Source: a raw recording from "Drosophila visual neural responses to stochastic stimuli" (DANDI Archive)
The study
The authors alter ion channel expression in single cell types of the fly motion-detection circuit and ask how the timing of excitatory and inhibitory inputs relates to speed tuning. T4 (light edges) and T5 (dark edges) are direction-selective; T4 receives excitation from Mi1 and Tm3 and inhibition from Mi4 and CT1.

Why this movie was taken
It is one of many recordings comparing manipulated flies with controls. By its label (T4T5_GC6f_Tm3) this is a genetic control: Tm3 driver, no manipulation, female. T4 and T5 in the optic lobe of a living fly express GCaMP6f (brighter when calcium rises), imaged by two-photon at 930 nm. Left: fluorescence, fixed contrast. Right: dF/F against each pixel's 25th percentile in this clip, -100% (black) to +716.6% (white), so no change is dark grey. The clip covers 0 to 59.69 s, the first 780 of 12762 raw frames, 4 averaged per frame (about 0.31 s at the stated 13 Hz; the series header says 3 Hz, taken to be an error). Visual stimuli were used, but their identity and timing here are not stored. Scale and orientation unknown. Stored frames appear motion-corrected; 107 raw frames were moved back, so black margins and jumps may be artefacts. Stripes or uniform flicker are probably stray stimulus light. Bleaching is uncorrected.

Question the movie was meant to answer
Where and when, if at all, does calcium change in T4 and T5 cells of this control fly during the session's first minute?

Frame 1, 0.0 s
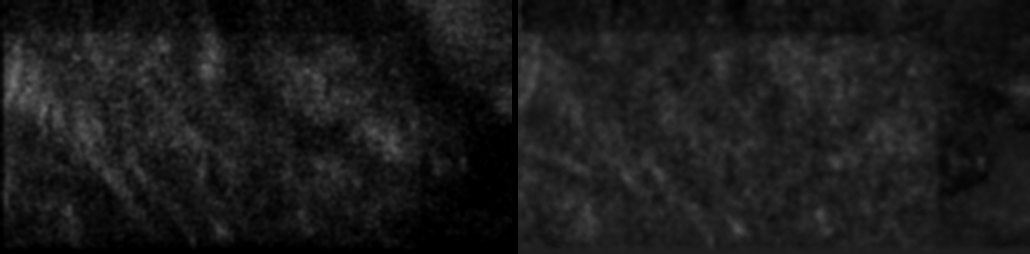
T4 and T5 cells, the fly's first strongly direction-selective neurons, are close to resting calcium as the clip opens. Both types send axons to the lobula plate, where terminals sort into four layers by preferred direction. T4 dendrites lie in the innermost medulla and T5 dendrites in the outer lobula. In T4, as known from other work, excitation from Mi1 and Tm3 and inhibition from Mi4 and CT1 arrive from neighbouring points in space with different delays. Motion in the preferred direction therefore depolarises the cell, calcium enters and GCaMP6f brightens. The study asks how input timing sets speed tuning; this Tm3-driver control shows the unmanipulated circuit.

Here the neurites give only dim fluorescence, as expected of GCaMP6f at low calcium. An oblique band with fine, fibre-like strands and a few broader patches stand out, probably bundled axons and terminal-rich neuropil, though I cannot assign layers or separate T4 from T5. Their visibility reflects neurite density and expression as much as activity. dF/F stays near the no-change level, with weak, grainy elevations, including the small spot in the close-up, that one frame cannot distinguish from photon noise or slight misalignment. No cell is clearly responding yet, and whether a stimulus is on is unknown.

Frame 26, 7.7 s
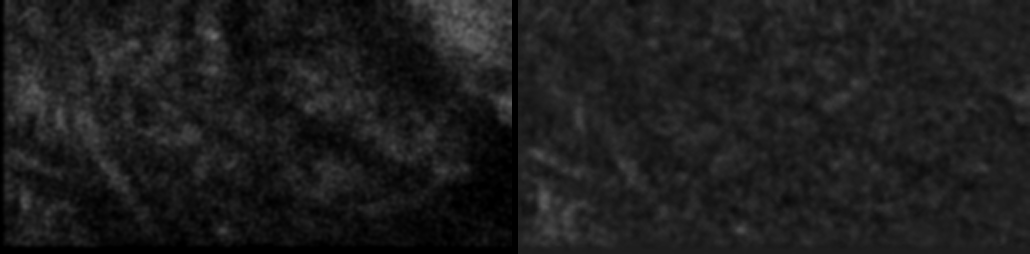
T4 and T5 cells remain near resting calcium over these eight seconds, with no response that spreads through the neuropil or builds up in one group of terminals. What changes most is which neurites lie in the imaged plane. Fine axon-like strands stand out sharply at about 1 s, fade and reappear in slightly different places, and their dF/F streaks come and go with them. GCaMP6f can rise quickly, but calcium entry would brighten a neurite in place, so small brain movements through the thin two-photon section are the likelier cause.

The most persistent candidate is a short oblique neurite near the edge of the fibre bundle, elevated from about 4 s and still faintly so at 7.7 s. This could be modest calcium entry, or a fibre drifting into focus over a dim baseline. The bright corner neuropil, separated by a dark gap, stays steady with flat dF/F, so its brightness probably reflects dense reporter, not current activity.

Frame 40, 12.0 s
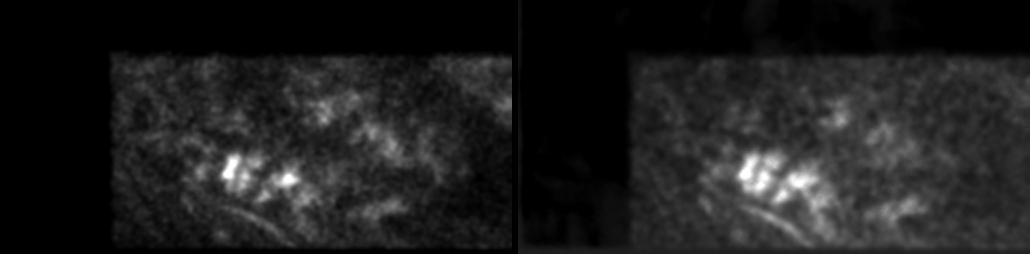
T4 and T5 cells leave the resting state in two steps. First, from 8.0 s, the oblique axons brighten, then a bouton-like spot at 8.6 s and a compact central patch from 8.9 s, probably terminals or dendrites of a few neighbouring cells. Two patches near the field edge join by 9.5 s; all of these dim by 11.1 s. The corner neuropil stays steady and in place while the axons rise, which favours calcium entry over a depth shift, although movement is not excluded.

Then a travelling burst begins. A neurite near the lower border, far from the axons, rises at 11.1 s and is intense by 11.4 s; by 11.7 s three clusters are active, and at 12.0 s the peak lies in a lobed cluster closer to the axons. The fixed structures still line up where the large registration shift leaves them in view, so this is probably real recruitment. Background in the cell-poor gap also rises about threefold from 8 s, probably stray stimulus light; a brightening screen would fit a light edge, to which T4 responds, but the stimulus is unknown.

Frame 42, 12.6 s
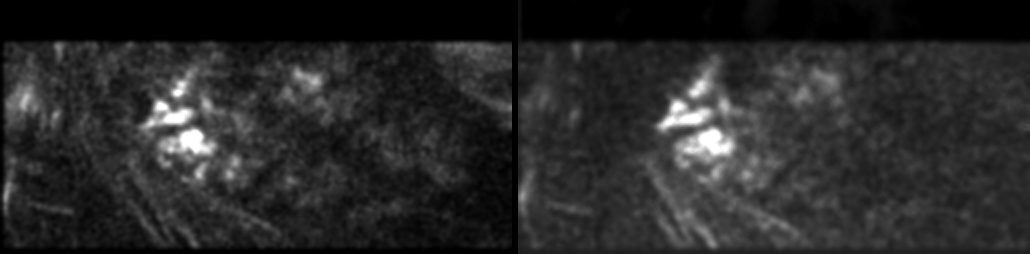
T4 and T5 activity travels on through the neuropil: calcium rises in one group of neurites after another as those behind fade. The lobed cluster active at 12.0 s gives way by 12.6 s to intense neurites farther along, beside the fibre bundle, with strongly raised dF/F. A separate, weaker patch across the neuropil shifts the same way and fades, and a third, near the lower border, disappears. By 12.6 s the axons and corner neuropil are back in their usual places, so sideways brain movement cannot explain a peak that has moved across much of the field since 11.4 s.

T4 and T5 are arranged retinotopically, so a contrast edge sweeping the eye would recruit neighbouring columns in turn; parallel patches could be dendrites and terminals, or different layers, seeing the same motion. That is an inference, since the stimulus is unknown. Several oblique axons sharpen at 12.6 s, which suggests a depth shift may also contribute, so response size remains uncertain.

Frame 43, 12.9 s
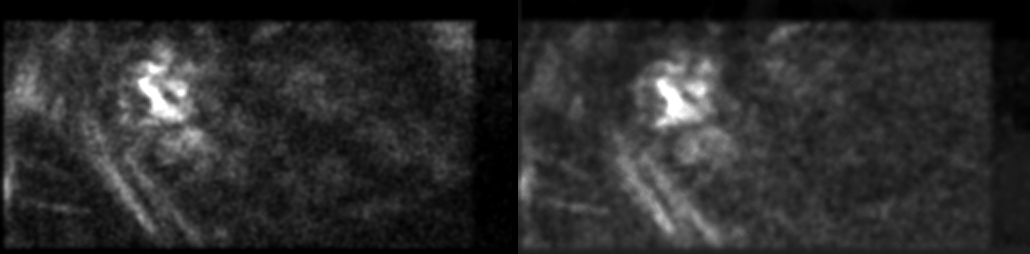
The wave of calcium moves one more step through the T4 and T5 neurites beside the fibre bundle. Of the two bright groups at 12.6 s, the one nearer the lower border drops to a faint, rounded patch, while the farther one stays intense as a single oblique, branched block, so the peak has advanced along the same path. The weaker patch across the neuropil has almost gone too. GCaMP6f decays over hundreds of milliseconds, so so large a fall in 0.3 s is fast but not impossible once calcium entry stops in the cells recruited first.

The active area as a whole does not shrink, because the oblique axons gain dF/F as the first group fades. These axons may carry the same response, although they now look like fewer, thicker strands. The registration margins change, but the fixed structures still match their usual places, so the advance is probably real. A small depth shift could still have removed some neurites from the plane, so the fading group's decay rate is unreliable.

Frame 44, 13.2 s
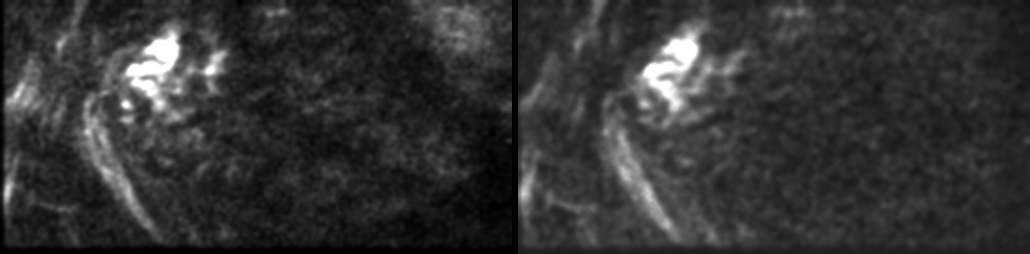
The T4 and T5 burst beside the fibre bundle keeps travelling and growing: the block active at 12.9 s is replaced by a larger, folded ribbon reaching farther from the lower border. Its narrow dark gaps suggest several active branches or terminals packed around silent or unlabelled processes. The rounded patch nearer that border has faded into weak texture. Recruitment of farther cells while those behind quiet is what the travelling activity seen since 11.4 s predicts.

A smaller cluster alongside the ribbon is clear in fluorescence but only modest in dF/F, so it probably has a brighter baseline and a smaller calcium rise. Most of the remaining neuropil stays near baseline, so stray light cannot explain the ribbon. The paired axon strands now look like one curved bundle with raised dF/F; the section may have shifted a little in depth, and some of the ribbon may be newly in plane, but the axons could also be active.

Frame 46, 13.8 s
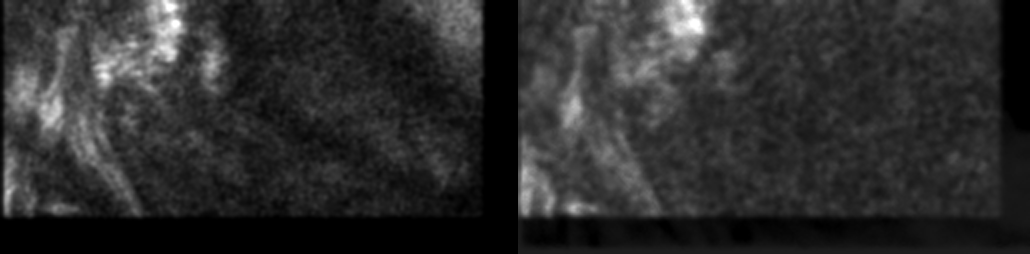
Calcium now falls in most of the T4 and T5 neurites beside the fibre bundle, and the end farther from the bundle stays active longest. The folded ribbon first breaks into two strongly active groups. By 13.8 s the nearer group has dropped to weak dF/F, while the farther one is dimmer but still clearly raised, at the edge of the imaged field. This would fit calcium clearing first from cells recruited earlier, as in the proposed travelling activity, though the stimulus remains unknown.

The nearer neurites still fluoresce visibly with little dF/F, as does the small neighbouring cluster, so both probably have dense reporter and a bright baseline. However, the axons split into separate strands and then blur together, and the registration shift is large. Brain movement within the averaged frames or a change of depth could therefore lower the peak and hide some active cells, so the decay rate is unreliable. The rest of the neuropil stays near baseline.

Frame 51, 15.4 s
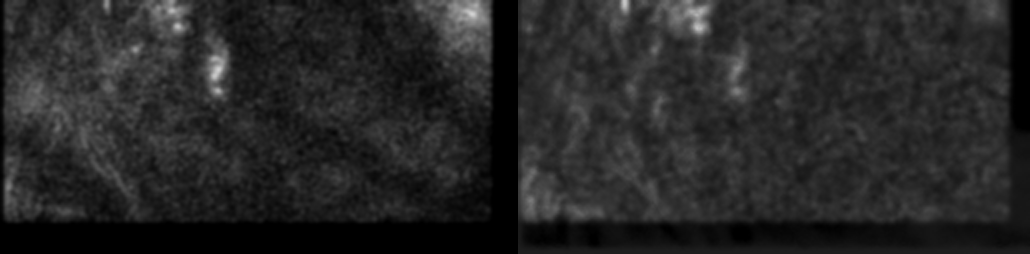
Most T4 and T5 neurites beside the fibre bundle return toward resting calcium, ending the strong burst that began near 11.4 s. The nearer group loses most of its brightness by 14.5 s and then fades slowly to a few faint spots. The farther group, brightest at 13.8 s, drops to modest dF/F but remains raised at the field edge. Such a decline would fit calcium being pumped out and GCaMP6f releasing it once excitation stops.

The small neighbouring cluster behaves differently: from 14.2 s it stands out in place, with modest but persistent dF/F through 15.4 s. My earlier view that dense reporter explains it is therefore incomplete; a weaker, later calcium rise is plausible, although a depth shift could also bring it into focus.

The axons remain visible until 15.1 s and almost vanish by 15.4 s, while the corner neuropil brightens slightly. Dimmer illumination cannot explain that, so this last loss probably reflects movement out of the plane, rather than calcium clearance alone.

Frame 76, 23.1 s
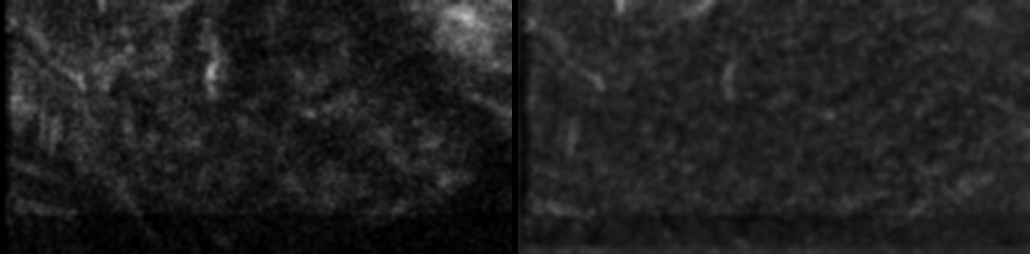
T4 and T5 cells settle back to near-resting calcium, and no new burst follows in these eight seconds. The farther group, at the field edge, is the last to go: it shrinks to a few spots by 16.6 s, is still modestly raised at 17.8 s and is almost flat by 19.1 s. A tail of several seconds outlasts GCaMP6f's own decay (1 to 5 per second at 20 °C in vitro, PMC5138832), so weak continuing excitation or slow calcium clearance is probable, although edge movement could contribute.

The small neighbouring cluster loses dF/F gradually after 15.4 s, which fits a fading calcium rise. It blurs at 21.8 s, then returns as a thin neurite with little dF/F at 23.1 s, so dense reporter also keeps it visible.

The axons lost at 15.4 s are sharp again at 16.6 s, supporting movement out of the plane. A faint, even background also stays high, even in the cell-poor gap, until about 21 s and then declines; that is probably stray stimulus light, so it should not be read as weak activity everywhere. The corner neuropil brightens beyond this until about 19 s, through a depth shift or its own calcium.

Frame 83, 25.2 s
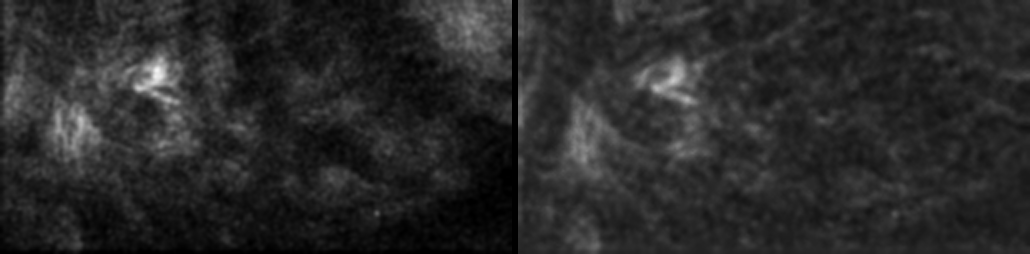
A second burst of calcium travels through the T4 and T5 neurites, along the same curved band and in the same direction as the first, about twelve seconds later. It begins at 23.4 s in neurites near the lower border, though the registration edge may cut off its true start. By 24.0 s nearby groups are active, and by 24.6 s a compact, intense group has taken over closer to the axon strands, while the earlier ones fade. Activity then spreads into a lobed column and by 25.2 s is strongest in branched neurites farther from that border. Repeated recruitment of neighbours in the same order, over a path much longer than any tissue displacement, is strong evidence that the travel is real. A moving edge crossing neighbouring receptive fields would explain it. The even background falls over these seconds, probably stray light from a darkening screen; a dark edge, to which T5 responds, would fit, but the stimulus is unknown.

A separate patch across the neuropil appears at 24.0 s and fades after 24.6 s, possibly another layer or dendrites. The axon strands broaden and gain dF/F, but depth movement could contribute, and may exaggerate the abrupt handovers.

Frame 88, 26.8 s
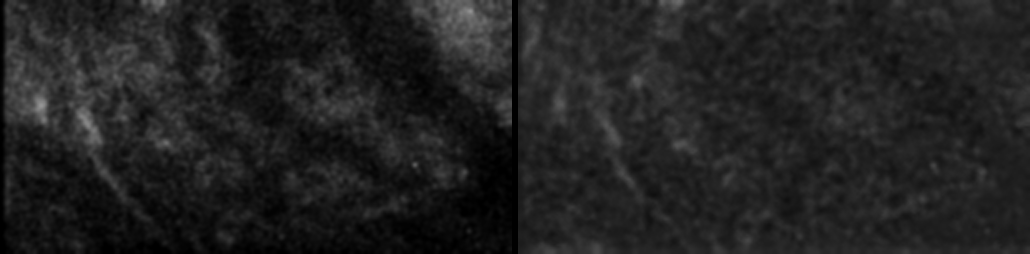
The second burst reaches the last neurites of its path and then collapses, with calcium in T4 and T5 falling toward rest within about a second. At 25.5 s the branched neurites are at their most intense, and a short process beside the axon strands joins them. Both dim by 25.8 s and are nearly flat by 26.5 s. This pace is compatible with GCaMP6f's decay once calcium entry stops, and the brief peak at each place fits a passing stimulus better than sustained drive. A small spot at the field edge beyond the branched neurites is bright at 26.2 s, faint at 26.5 s and gone by 26.8 s, so the activity may have continued in its earlier direction, out of view.

Unlike the first burst, this one leaves no obvious lingering cluster. The fan of axon strands narrows to one oblique axon with modest dF/F, probably through both calcium decay and a depth shift. The corner neuropil stays bright, so dimmer illumination cannot explain the collapse.

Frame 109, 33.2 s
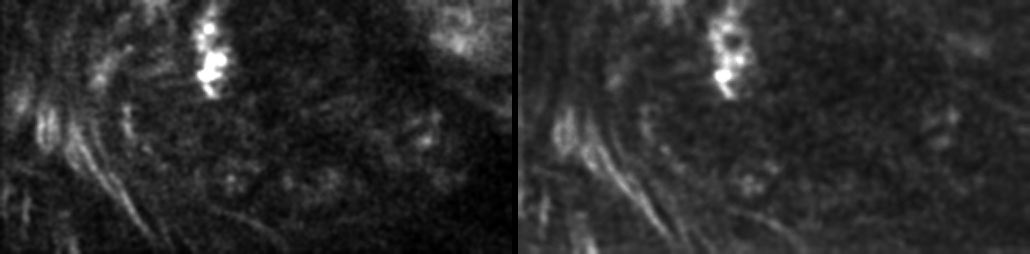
T4 and T5 cells rest for about five seconds, then a third burst of calcium enters from the field edge. From 27.7 to about 31.7 s dF/F is nearly flat. The axon strands brighten first, from 32.0 s; at 32.6 s small spots light up at the edge where the second burst left the field, by 32.9 s activity has spread inward, and by 33.2 s a beaded column deep to the axon strands is intensely active, where only a dim strand had been visible. Brightening along an existing strand favours calcium entry, and the beads are probably closely packed terminals or swellings of a few neighbouring cells. Strong activity now recurs roughly every ten seconds, which would fit repeated stimulation, though its timing is unknown.

Faint clusters also appear across the neuropil at 33.2 s. The axons rise before the corner neuropil changes, so their dF/F may be partly calcium. The corner then changes shape and texture, so a depth shift probably explains some of the weaker, widespread change, but is unlikely to account for the column's intensity.

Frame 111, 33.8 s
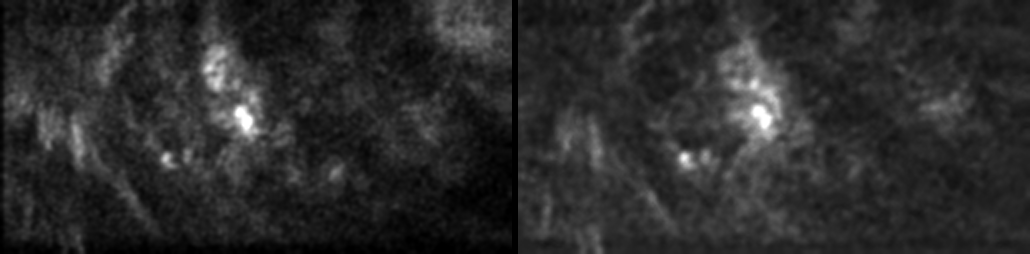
The third burst is now travelling: T4 and T5 neurites nearer the lower border are recruited as those first active lose calcium. The beaded column at the field edge gives way at 33.5 s to an intense lobed group, with a weaker group just beyond it. By 33.8 s the lobed group has dimmed and the peak lies in a compact pair of spots, probably terminals, farther along. This runs opposite to the first two bursts, which moved away from that border, and it follows a parallel band set farther from the axons rather than retracing theirs. An edge moving the other way would explain both: as known from other work, opposite directions drive T4 and T5 cells of different lobula plate layers (PMC5582866). The layers cannot be identified here and the stimulus is unknown.

A small process between the column and the axons is also bright at 33.5 and 33.8 s, while a patch across the neuropil rises at 33.5 s and then weakens. The axons blur and the corner neuropil loses texture, so a depth shift probably sharpens these handovers, though the corner's small displacement cannot explain the travel.

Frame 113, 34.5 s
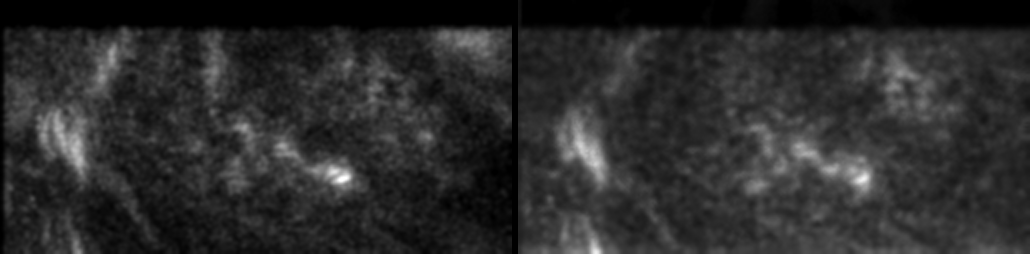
The third burst keeps travelling through the T4 and T5 neurites, now as a clear relay. The paired spots that peaked at 33.8 s stay active at 34.2 s while a second group lights up beyond them. By 34.5 s both have dimmed and the peak sits at a third spot, farther from the axons and nearer the lower border. Each group rises and fades almost in place, and the third was already faintly visible before its dF/F rose, which favours calcium entry over drift. A moving edge crossing neighbouring receptive fields would explain this order.

Across the neuropil, a different cluster flares at 34.2 s, farther from that border than the faint patch before it, then weakens. This may be another layer or dendritic field with a differently oriented map.

The small process beside the axons has faded. The axons gain dF/F through 34.5 s, but additional thin fibres appear briefly, so a depth shift may contribute.

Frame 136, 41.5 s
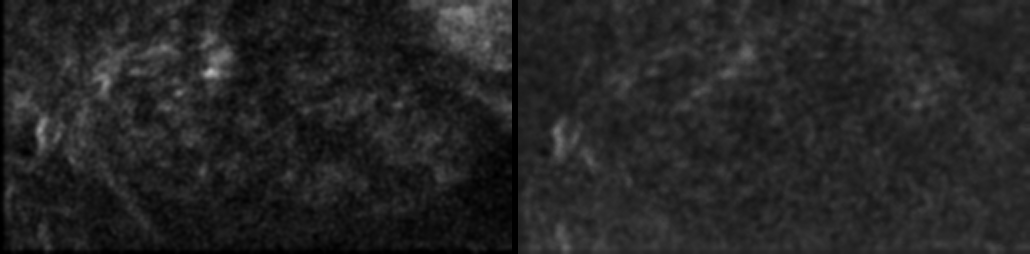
The third burst completes its relay and then ends. At 34.8 s it reaches two clusters still farther from the axons, one near the lower border and one across the neuropil; both are faint by 35.1 s and almost flat by 35.7 s. No new burst follows through 41.5 s. So rapid a fall is compatible with GCaMP6f decay once calcium entry stops, and each drive was probably brief.

The axon strands behave differently. Their dF/F is highest from about 35 to 36.6 s, when the neurites beyond them are already silent, then falls smoothly to about half by 40 s, while the corner neuropil and the rest of the section stay in register. A gradual decline without a jump fits lingering calcium in these axons, perhaps from drive outside the imaged plane, at least as well as a slow depth shift; this movie cannot separate the two. A faint, even background stays raised, probably stray stimulus light.

The strand where the third burst began keeps fluorescing with modest, declining dF/F, including compact spots at 41.5 s, so it probably holds dense reporter near resting calcium.

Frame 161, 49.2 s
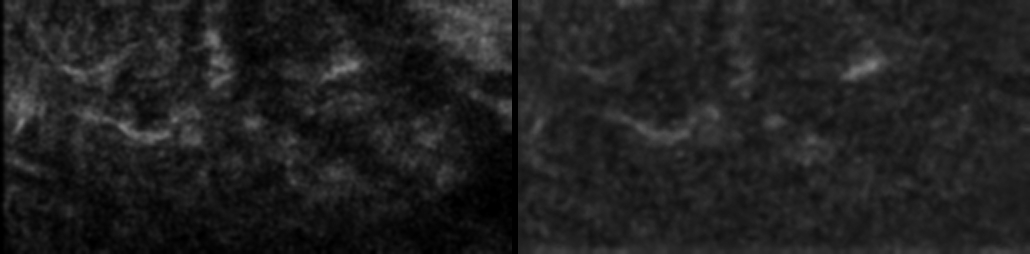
T4 and T5 cells rest until 44.6 s, apart from a weak rise around 42.5 s in the strand where the third burst began. A fourth burst then travels the same band in the same direction as the third, about twelve seconds later. It enters at the field edge at 44.9 s, fills the column at 45.2 to 45.8 s together with a branching process toward the axons, and reaches two groups at 46.2 s, one farther along the band and one near the corner neuropil. By 46.8 s the peak is a two-lobed cluster much nearer the lower border and farther across the neuropil; it fades from 47.1 s and is gone by 48.0 s. These cells are thus recruited repeatedly in the same order, as a repeated direction of motion would do. The even background declines from about 44 to 49 s, which would fit a dark edge if it is stray stimulus light.

The streaky dF/F across the neuropil from 47.1 to 48.0 s accompanies a sideways shift and is largely misalignment with the baseline. The short neurite near the corner, active at 46.2 s, is modestly raised again from 48.9 s, perhaps a weak second response, but a curved axon is also sharper, so depth movement remains possible.

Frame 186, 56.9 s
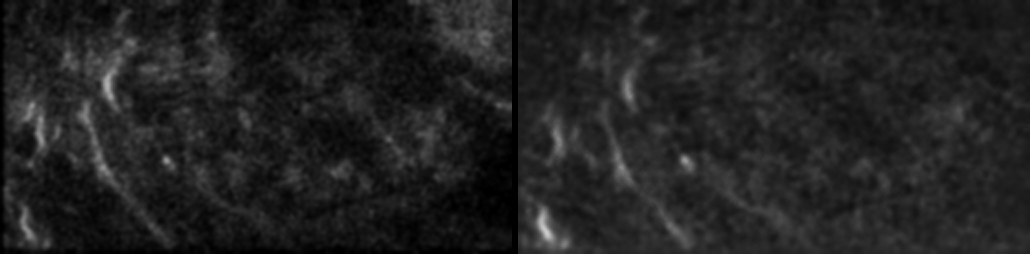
T4 and T5 cells rest for most of this interval, with dF/F almost flat from 51.7 to 55.7 s and no travelling burst. The short neurite near the corner neuropil has nearly faded by 50.5 s, but the curved axon is lost over the same time, so calcium decay and movement out of the plane remain equally possible. A few weak spots at the far side of the neuropil at 50.5 s are also gone by 51.7 s.

From 56.0 s the axon strands brighten again, and by 56.6 s a small spot, perhaps a bouton or a fibre in cross-section, joins them. The same strands and spot lit up in the same order and places between 8.0 and 8.6 s, 48 s earlier, and the corner neuropil is steady until 56.6 s. Recurrence of particular fibres favours calcium entry tied to a repeating stimulus, although movement that repeats with the stimulus is not excluded. The even background starts to rise too, as it did then, which would fit a brightening screen. The corner changes only at 56.9 s, so a depth shift may add to the last step. No compact neurite group is strongly active yet.

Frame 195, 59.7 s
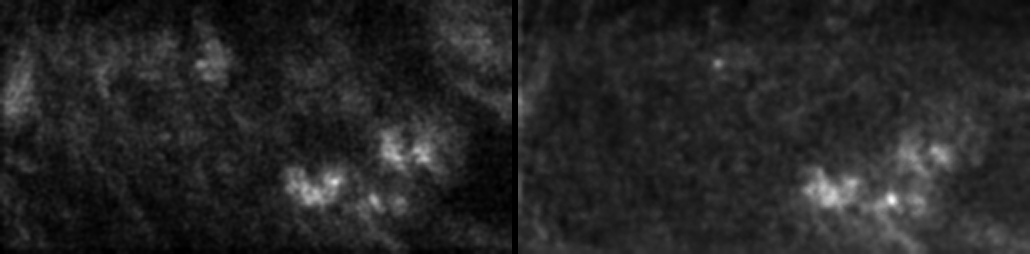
T4 and T5 cells begin a fifth episode of calcium activity in two steps, repeating the sequence that opened the first. From 57.5 s a beaded group in the central neuropil rises, with a second nearer the lower border by 57.8 s and an oblique patch toward the opposite edge at 58.2 s. The second dims by 58.5 s, and the central group fades almost in place by 59.1 s while the curved axon remains visible, which favours calcium decay over loss of focus.

A travelling burst then starts where the first did: a neurite near the lower border, far from the axons, is raised at 59.1 s and intense at 59.4 s, and by 59.7 s clusters on both sides of it are strongly active, almost the same pattern as at 11.7 s. The cells therefore answer again 48.0 s later, in the same order, as they would if the stimulus sequence repeats every 48 s. The even background is rising as it was then, which would fit a light edge and T4, but the stimulus is unknown.

Strong travelling bursts thus begin about every 9 to 14 s in this control fly, along two bands in two directions; the clip ends before this one decays.

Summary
T4 and T5 compare delayed inputs from neighbouring points in space. As known from other work, preferred-direction motion depolarises them, and calcium entry brightens GCaMP6f. Here their neurites were near rest until 8 s, when axon strands and then small central groups brightened. Travelling bursts followed, each crossing the field in about 2.5 s. The first (11.1 to 13.8 s, with a tail to about 19 s) and second (23.4 to 26.2 s) ran from the lower border along one curved band. The third (32.6 to 35.1 s) and fourth (44.9 to 47.4 s) ran the opposite way along a parallel band farther from the axons. A fifth episode from 56 s repeated the first, 48.0 s later, and its burst had just begun when the clip ended. Between bursts the neuropil was mostly quiet. Such ordered, repeating recruitment strongly suggests contrast edges crossing retinotopic neighbours, although the stimulus is unknown. Axon strands also brightened reproducibly, so some of their signal is probably calcium, but depth shifts contribute.

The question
Calcium does change. It rises in compact groups of neurites that relay activity: from the lower border toward and along the axon strands (11.1 to 13.8 and 23.4 to 26.2 s), and from the opposite field edge back toward that border (32.6 to 35.1 and 44.9 to 47.4 s). Weaker patches flare in parallel across the neuropil. Activity is near rest at 2 to 7.7, 27.7 to 31.7 and 51.7 to 55.7 s. In another Tm3 control, bursts occur at similar times, also in two directions along offset bands and also repeating after 48 s, which argues for a stimulus-driven response. A faint, even background is raised at about 12 to 21 and 36 to 44 s, probably stray stimulus light; it is too small and even to explain the bursts. Response sizes and decay rates are unreliable because the section moved and some pixels saturate. T4 cannot be separated from T5, nor layers or tuning assigned. Comparison with manipulated flies needs other recordings.

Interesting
1. Oppositely directed bursts used separate, parallel bands, and each band was used twice. In other work opposite directions drive different lobula plate layers (PMC5582866), so the bands may be two layers with matching retinotopic maps. I am confident of the travel and the offset, and moderately confident of the cause. Stimulus records and layer-specific labelling would test it.

2. The even background rose around the first, third and fifth bursts and fell around the second and fourth, at matching times in other control flies. If this is stray screen light, light and dark edges alternated, and T4 and then T5 may have carried successive bursts. Confidence is moderate for the stimulus, low for cell type. Labelling T4 and T5 separately would test it.

3. The first burst left activity for about five seconds, and axon strands stayed raised for about as long after the third, whereas most neurites quieted within one or two. Continuing excitation, slow calcium clearance or depth drift could explain this. Confidence is low to moderate. Repeated identical stimuli with a calcium-insensitive reference fluorophore would help.

